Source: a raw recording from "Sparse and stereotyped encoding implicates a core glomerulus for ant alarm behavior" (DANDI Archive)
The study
The authors image the antennal lobe, the brain's first smell centre, in living clonal raider ants (Ooceraea biroi) by two-photon microscopy. They ask how alarm pheromones are represented across its glomeruli and how alike this is between individuals.

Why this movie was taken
It is one of many recordings in which ants received an alarm pheromone, a general odorant or paraffin oil (negative control). Here a worker 97-104 days into adulthood got 48% 6-methyl-5-hepten-2-one from 2.3 to 7.3 s. Its olfactory sensory neurons express GCaMP6s (ObirOrco-QF2, 15xQUAS-GCaMP6s), brighter when calcium rises. Right antennal lobe; up is lateral, right is anterior, though the picture may be rotated or mirrored. Left: fluorescence, dim planes brightened. Right: rise over the first two volumes, black 0% or less to white +150%; falls are not shown. Each frame is a maximum projection of 8 of 33 planes, 15 µm apart (depths 35-140 µm), so depth is lost. 40 volumes, about 1.2 s apart, 0 to 47.18 s; 0.385 µm per pixel. Sideways shifts were corrected per plane, but not depth drift or bleaching; movement can cause speckle, patches or bright edges at right. Not selected for content; may be uneventful.

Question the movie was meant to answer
Does calcium in the antennal lobe change around the odour, and if so where, when and for how long?

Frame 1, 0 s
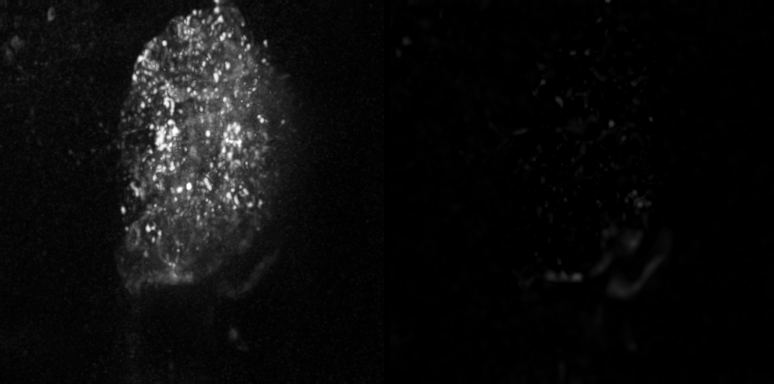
The axon terminals of olfactory sensory neurons fill this antennal lobe. Each neuron runs from the antenna to a glomerulus, where, as in other insects, axons sharing a receptor type converge and synapse onto projection neurons and local interneurons. Ants have several hundred glomeruli, so a smell is probably read from which ones are active. When odorant opens receptor-Orco channels, the neuron depolarises and spikes, and calcium enters its terminals and drives transmitter release. Because GCaMP6s sits in these sensory neurons, the movie reports the input to the lobe, not the output of projection neurons or interneurons. The ketone 6-methyl-5-hepten-2-one, an alarm substance in various ants, will test whether few or many glomeruli receive that input.

The lobe is now at baseline, 2.3 s before odour. Diffuse GCaMP signal outlines the neuropil, whose glomerular borders blur where depths are overlaid. Many bright points stud it; they may be axonal swellings, or clumped indicator or autofluorescent deposits in this old worker, so brightness alone does not mean activity. The rise map is almost empty, as expected since this volume helps define its own reference. The faint specks and the streaks at the lobe's margin probably reflect noise or slight movement, so no glomerulus shows a convincing response.

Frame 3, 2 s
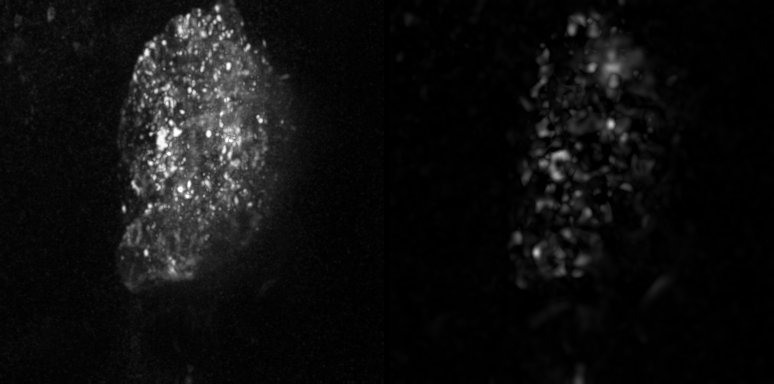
The lobe has moved as the odour arrived, and sensory axons in one or two spots may also have begun to respond. This third volume is the first taken after odour onset at 2.3 s. The bright puncta have shifted and rearranged since the volume before, a body far medial to the lobe has come faintly into view, and another nearer the medial edge has dimmed. The speckles and crescents now spread across the rise map therefore probably trace displaced tissue rather than hundreds of glomeruli firing together. Tissue at the medial margin was already shifting between the two baseline volumes, so muscle activity or haemolymph pumping is at least part of the cause; one volume cannot tell whether the ant also reacted to the ketone.

Two rises look different. One is smooth and diffuse in the lateral-anterior lobe, about 12 µm across; the other is a fainter halo around a bright central-anterior spot. Both are broader than the puncta and roughly glomerulus-sized, as expected if axons sharing a receptor load calcium together. Spiking can raise GCaMP6s within a second, so the timing fits, but depth drift could also bring brighter neuropil into view. A true response should follow the odour rather than the tissue.

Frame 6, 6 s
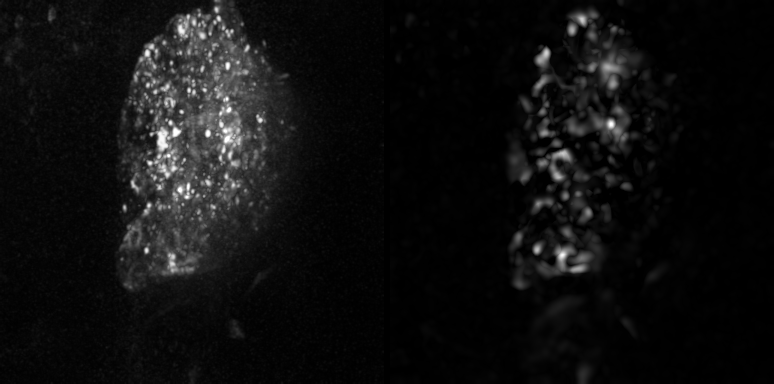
With odour still flowing, sensory axons at the lobe's posterior margin have probably begun to load calcium. A smooth patch about 10 µm wide, roughly halfway along that margin, is absent at 4 s, appears at 5 s and is stronger at 6 s. It builds over several volumes under the odour, as receptor-driven firing should, rather than appearing in one jump with the general rearrangement at 2 s. The core of the lateral-anterior rise is also still up; it was strongest near 4 s and has since levelled off, as if calcium entry were balanced by extrusion. The halo around the central-anterior spot is about as strong as at 4 s. Most of the lobe shows no comparable smooth rise, so any input appears restricted to a few glomeruli.

Persistence alone is weak evidence, because the central ring and much of the speckle persist too, as a lasting displacement since baseline would make them. Tissue beyond the medial edge appears and vanishes between volumes, the far-medial body flashing up at 5 s, and the medial margin flickers with it, suggesting continuing pumping or muscle movement. A fall after odour ends at 7.3 s, with the speckle unchanged, would favour calcium.

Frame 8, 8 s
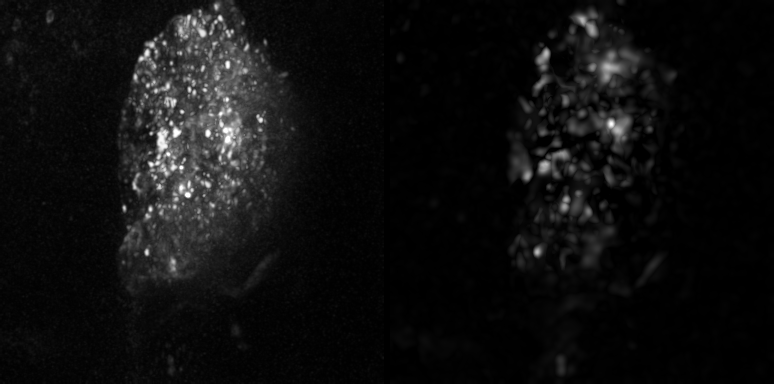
Sensory axons at the posterior margin have probably just passed the peak of a calcium response, about a second after the odour ends at 7.3 s. Their smooth patch was strongest at 7 s, at nearly 40% above baseline in its centre, and has begun to weaken. In the central-anterior lobe, by contrast, the rise around the bright spot has grown clearly since 6 s, from about 45% to 60%. The core of the lateral-anterior rise is back near its 4 s strength. Rising signal after the odour does not by itself show continued firing: ketone may linger on the antenna, terminals need time to extrude calcium, and GCaMP6s releases it over a second or more.

The medial lobe has shifted again. Its strong rises at 6 s have mostly faded, its bright medial margin has dimmed, and an elongated structure outside the lobe has come into view, while the central ring has broken up. Tissue movement explains these changes better than glomeruli switching off. That the smooth areas followed courses of their own while the speckle rearranged modestly favours calcium there, although uneven drift could still contribute.

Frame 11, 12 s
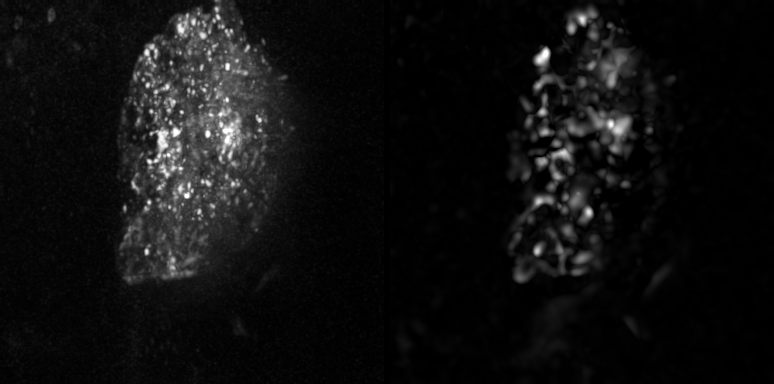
The sensory axons behind the smooth rises are now parting ways, almost 5 s after the odour ended. Those at the posterior margin are probably unloading calcium: their patch has faded to about half its 7 s strength, gradually and without a jump, as a response ending with the odour should. The core of the lateral-anterior rise has also lost about a third since 8 s, though the diffuse rise around it only flickers. The central-anterior rise keeps growing, to about 75%, and has spread from a small spot into a compact, glomerulus-sized area.

GCaMP6s usually decays within a few seconds once firing stops, so growth this late needs lingering ketone, prolonged firing or a slow drift of bright neuropil into view. In flies, calcium in some sensory-axon terminals does outlast the odour [PMC5960692].

The medial lobe is still moving: its edge has drawn in toward the lobe, and new arcs and speckles line it in the rise map. A compact spot at the lateral-posterior margin was bright at 10 s, dim at 11 s and bright again at 12 s, and the central ring has re-formed. A smooth patch medial to the ring was strongest at 11 s; so late after the odour, tissue shift is its likelier cause.

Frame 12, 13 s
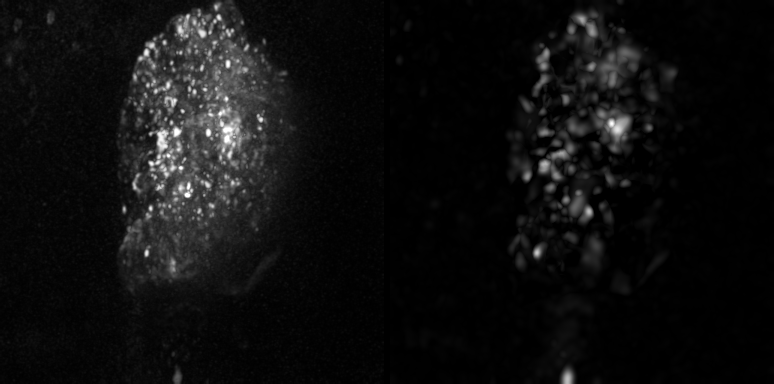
The medial lobe has moved again, while the sensory axons behind the smooth rises show little further change almost 6 s after the odour ended. The bright medial margin has dimmed and most of the arcs along it have gone from the rise map. The central ring has partly broken up, an elongated structure beyond the medial edge has become clearer, and the far-medial body is bright again. This resembles the arrangement at 8 s, so the tissue may be swinging between similar positions, as muscle contraction or haemolymph pumping could make it do.

The central-anterior rise has kept its shape and brightness while the ring and margin changed, so it is not simply following this movement. A lasting depth offset could still hold it up, as could continued firing or slowly clearing calcium. The posterior-margin patch stays at about half its peak, the lateral-anterior core a little below its 12 s level, and the smooth patch medial to the ring remains.

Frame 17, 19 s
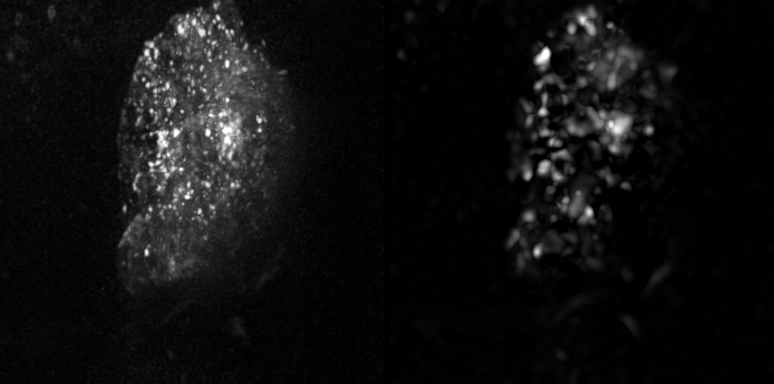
Sensory axons in the central-anterior lobe have probably gone on loading calcium after the odour, and now hold it at a plateau. Their rise climbed again to about 90% by 15 s and has stayed at roughly 80-100% since, nearly 12 s after the odour ended. From 4 s onward this compact area brightened more than almost anywhere else in the lobe. Neighbouring regions shifted their puncta over the same seconds without brightening as much, so drift alone explains it poorly, although some drift must contribute. Ketone clinging to the antenna or unusually prolonged firing could sustain such input.

Elsewhere the early signals have waned. The posterior-margin patch is down to about a third of its peak, and the core of the lateral-anterior rise to about half its 8 s strength, leaving a diffuse, flickering glow. Axons with different receptors could clear calcium at such different speeds, though shifting puncta blur the lateral-anterior case.

The compact lateral-posterior spot, which had flickered strongly since 6 s, is now bright more steadily. It borders a patch with no rise, which suggests bright tissue settling at a new position. The medial lobe keeps moving: its posterior edge flared at 15 s, and its anterior edge appeared at 18 s, then faded by 19 s.

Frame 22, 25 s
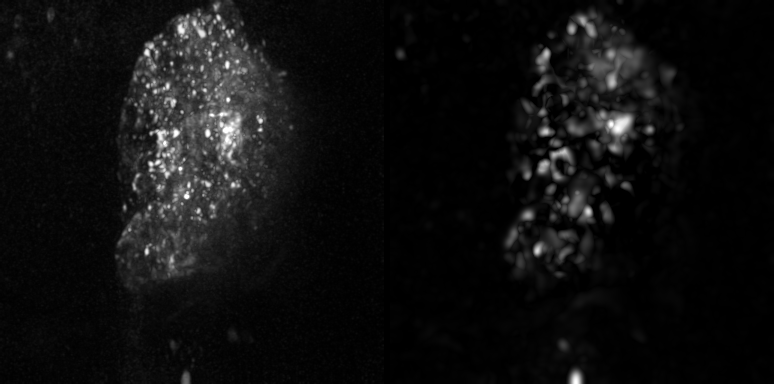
The central-anterior sensory axons still hold a raised, level signal almost 18 s after the odour ended, while the posterior-margin patch has nearly gone. That contrast argues against one lasting displacement of the whole lobe: the posterior-margin axons behaved as if calcium entered with the odour and was then cleared, and the central-anterior axons as if input continued. Bleaching would only lower both. Lingering ketone, prolonged firing or local depth drift could each sustain the central-anterior rise.

The lateral-anterior rise dipped at 22 s, then returned broader by 25 s. Its brightest part is now a streak just medial to the core that was bright under the odour; the core itself stays at little more than half its 8 s strength. This later brightening therefore probably reflects tissue shifting rather than the same axons reloading.

The compact lateral-posterior spot stayed bright to 24 s but weakened by 25 s, as shifting tissue could make it do. Tissue around the lobe is still moving: an elongated structure beyond the medial edge sharpened at 22 s and faded, and the body far medial to the lobe returned at 24 s, brighter by 25 s than before. It lies outside the glomeruli and was probably carried back into view by muscle activity or pumping.

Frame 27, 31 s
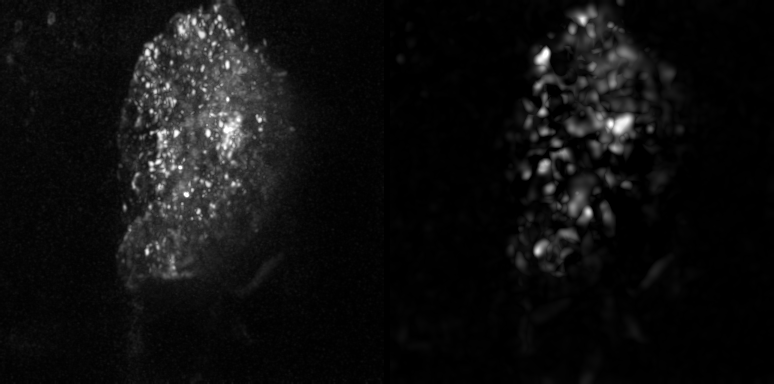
The central-anterior sensory axons keep their raised signal unchanged about 24 s after the odour ended, still more than 80% above baseline. In the lateral-anterior lobe the diffuse rise weakened at 30 s and broke into fine bands by 31 s, having been smooth and strong at 29 s. Terminals clearing calcium should dim gradually and evenly, so this late, abrupt banding probably reflects tissue moving during the scan. The posterior-margin patch stays near baseline, so nothing suggests a second response there.

The tissue around the lobe keeps moving. The bright body far medial to the lobe vanished by 27 s, returned at 29 s and was gone again by 31 s, while an elongated structure near the medial-anterior edge sharpened at 30 s and the central ring broke up. Such returns suggest repeated muscle contraction or haemolymph pumping, though one volume per 1.2 s is too slow to establish a rhythm. The lateral-posterior spot regained its strength by 27 s and held it, so its weakening at 25 s was brief.

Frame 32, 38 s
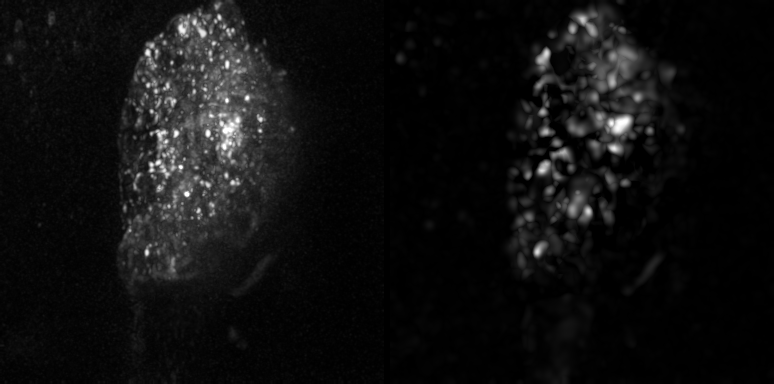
The lateral-anterior lobe again shows a smooth, broad rise, some 30 s after the odour ended, without evidence that its sensory axons have fired anew. The bands seen at 31 s fade by 33 s, the rise fills in by 34-35 s, and it stays, slightly dimmer, to 38 s. Calcium cleared from terminals should not reappear without new input, so this supports tissue movement as the cause of the banding, although spontaneous firing could also raise it. Its brightest part is again the streak beside the early core, not the core itself. The central-anterior rise barely changes, so its axons either still receive input or are held in view by a local depth offset.

Small bodies outside the lobe, beyond its lateral-posterior side, have brightened slightly since 34 s. They lie away from the glomeruli, so slow tissue shift is the likely cause, and some drift must therefore be acting on the lobe too.

Faster movement continues on top: at 35 s the medial margin flares as the bright far-medial body returns, and both fade by 36 s, probably through another contraction or pumping movement. The lateral-posterior spot weakens again by 38 s.

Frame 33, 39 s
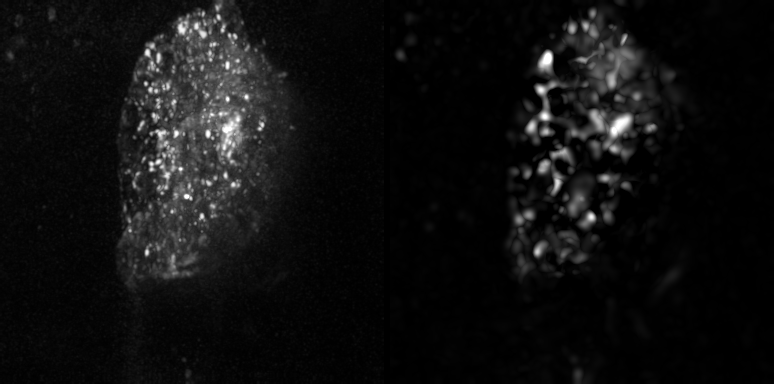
The antennal lobe has shifted again, and no sensory axons show a convincing new calcium response, about 32 s after the odour ended. Over one volume, separate rises in the posterior lobe have joined into a branching network, the central ring has opened into an irregular arc, and thin streaks cross the lateral-anterior rise. Axons sharing a receptor would load calcium within their own glomerulus, so bridges across the neuropil fit displaced bright tissue better than firing.

The surroundings agree: the elongated structure beyond the medial-anterior edge has almost disappeared, and the medial margin is drawn differently. Muscle contraction or haemolymph pumping remains the likely cause. The lateral-posterior spot is strong again, so its weakening at 38 s was another brief fluctuation.

The central-anterior rise stays bright but has become more elongated, so movement distorts its outline. That does not decide what raised it, since displacement would also reshape a glomerulus that really holds more calcium. The diffuse lateral-anterior rise persists beneath the streaks.

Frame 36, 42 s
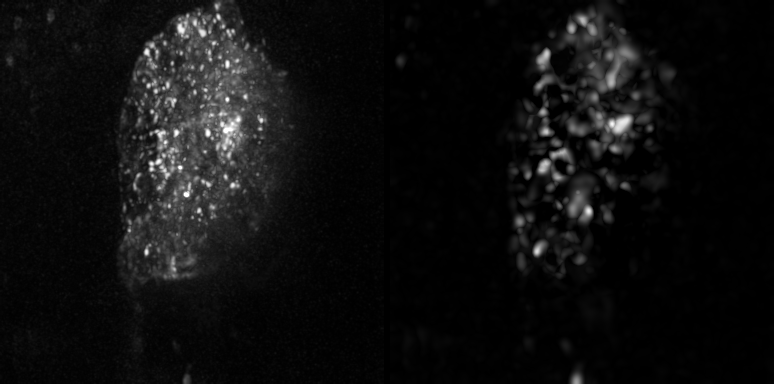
The lobe has moved back toward its earlier position, and again no sensory axons show a convincing new calcium response, about 35 s after the odour ended. The branching network across the posterior lobe held through 40 s, then broke into separate spots by 41 s, while the central ring closed again. Movement out and back explains this reversal better than many glomeruli switching on and off together. The surroundings moved too: elongated structures beyond the medial-anterior edge appeared at 40 s and faded by 42 s, when the bright far-medial body returned.

The central-anterior rise, stretched at 39-40 s, is compact again and only slightly dimmer than before the shift. It therefore survives a movement out and back, as a glomerulus holding raised calcium should, although a lasting depth offset would survive it too. The lateral-anterior rise has lost its thin streaks but keeps a diffuse glow, and the smooth patch medial to the ring has hardly changed. The lateral-posterior spot has weakened once more.

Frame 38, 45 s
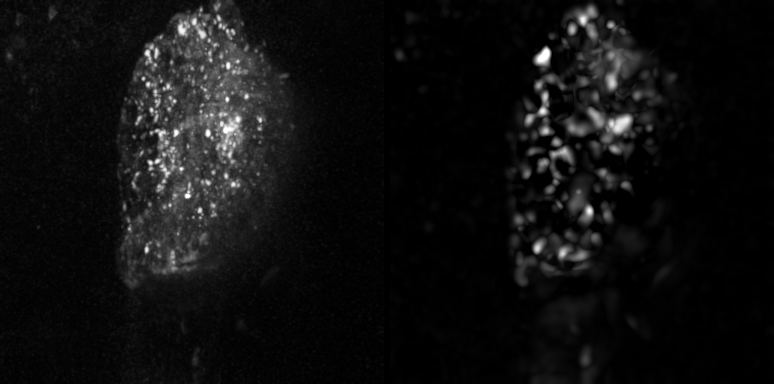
The medial side of the lobe has moved once more, while its sensory axons show no convincing new calcium response nearly 38 s after the odour ended. The bright far-medial body moved closer to the lobe at 44 s and was largely gone by 45 s, leaving a fainter elongated structure. As it faded, rises lined the medial margin and weak, diffuse patches appeared in the tissue beyond it. Those patches lie outside the glomeruli, so another contraction or haemolymph pulse explains this flare better than firing axons.

The movement is again uneven: the central-anterior rise and central ring, away from the margin, hardly changed, and the smooth patch medial to the ring dimmed only slightly. Thin streaks returned over the diffuse lateral-anterior rise, as at 39 s, and the lateral-posterior spot regained full strength. The central-anterior axons' signal thus stays high through yet another shift of the tissue around them, at about 85% above baseline.

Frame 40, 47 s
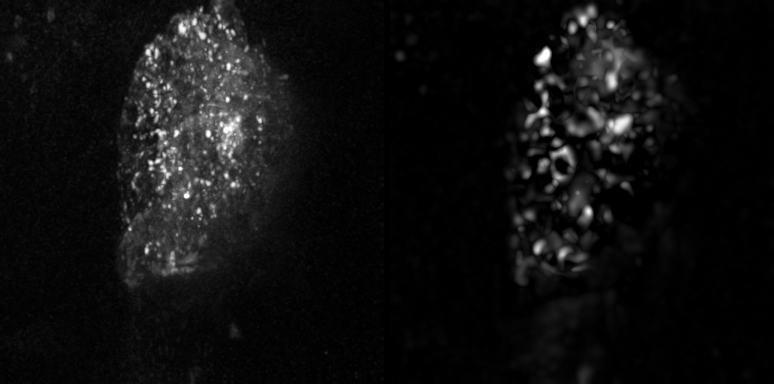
The central-anterior sensory axons end the recording with their signal still raised, almost 40 s after the odour stopped. Their rise brightened at 46 s and fell back to about 85% by 47 s, no more than its usual flicker. The lateral-anterior rise is still broad and diffuse, with its streaks softened. The medial margin and the faint patches beyond it dimmed at 46 s and partly returned, so the tissue was still moving, probably through muscle or haemolymph pumping.

Overall, calcium probably did rise in a few glomeruli, but movement keeps this from being certain. The central-anterior rise built from odour onset to about 15 s and then held. In recordings of two other ants given the same ketone, a central-anterior glomerulus also brightened slowly and stayed bright to the end, with less speckle around it. The posterior-margin patch rose and fell around the odour as a brief response should, but it could be spontaneous: in a repeat with this ant that region brightened about 80 s after the odour. The lateral-anterior core was brightest under the odour and then lost about half, though puncta shifted there. Most of the remaining speckle, and the late lateral-posterior spot, fit displacement better than firing.

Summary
Olfactory sensory axons carry odour signals from the antenna to the antennal lobe. In insects, axons sharing a receptor converge on one glomerulus; their firing lets calcium into the terminals, which drives transmitter release. GCaMP6s here reports that input, not the output of projection neurons. At 0 s the lobe was at baseline. By the first volume after odour onset (2.3 s), the lobe had shifted and smooth rises had appeared in the lateral-anterior and central-anterior lobe. The central-anterior rise built to about 90% by 15 s and held to 47 s, probably as lasting calcium in one glomerulus. A smooth patch at the posterior margin rose from 5 s, peaked at 7 s and had nearly gone by 25 s. The lateral-anterior core was brightest at 4-8 s and fell by about half by 17 s. Meanwhile the tissue kept moving, probably through muscle contraction or haemolymph pumping: a far-medial body came and went from 2 s, and a branching network joined the posterior lobe at 39-40 s, then broke up by 41 s. Displacement explains most of the speckle.

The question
Probably yes, in a few glomeruli, but movement keeps this short of proof. The central-anterior glomerulus is the best supported: it brightened from odour onset to about 15 s and stayed up for the rest of the recording, more than almost any other part of the lobe (12, 19, 31, 47 s). Two other ants given the same ketone show a similarly slow, lasting rise in a matching place. The posterior-margin patch (5-25 s) has the clearest timing around the odour but was seen only in this trial. The lateral-anterior core (2-12 s) is a weaker candidate, because puncta moved through it. No widespread response is visible, which fits the sparse alarm-pheromone input, a few of about 500 glomeruli, reported in this species [PMC11265976]. Falls are not shown, and drift since the two baseline volumes adds to all these sizes.

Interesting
1. The central-anterior signal grew after the odour ended and hardly fell in 40 s. Ketone clinging to the antenna, prolonged firing, slow calcium clearance or added drift could cause this. A lasting signal could keep an alarmed ant alert, but that is a guess. In a longer repeat with this ant, the same region brightened and then faded over about a minute, which favours a real but slow signal, with moderate confidence. A photoionisation detector at the antenna and recordings from the sensory neurons would separate the causes.

2. The posterior-margin patch behaved like a brief response, yet in the longer repeat that region brightened about 80 s after the odour. It may be spontaneous activity that happened to fall during the pulse; confidence is low. Repeated ketone, paraffin oil and no-odour trials would test it.

3. Bright puncta stud the neuropil throughout. They could be axonal swellings, indicator clumps or age-related autofluorescent deposits. That they exist is certain; their nature is not. Emission spectra, indicator-free nestmates, young workers and synaptic staining would separate these, and a calcium-insensitive marker would allow drift to be corrected in depth.

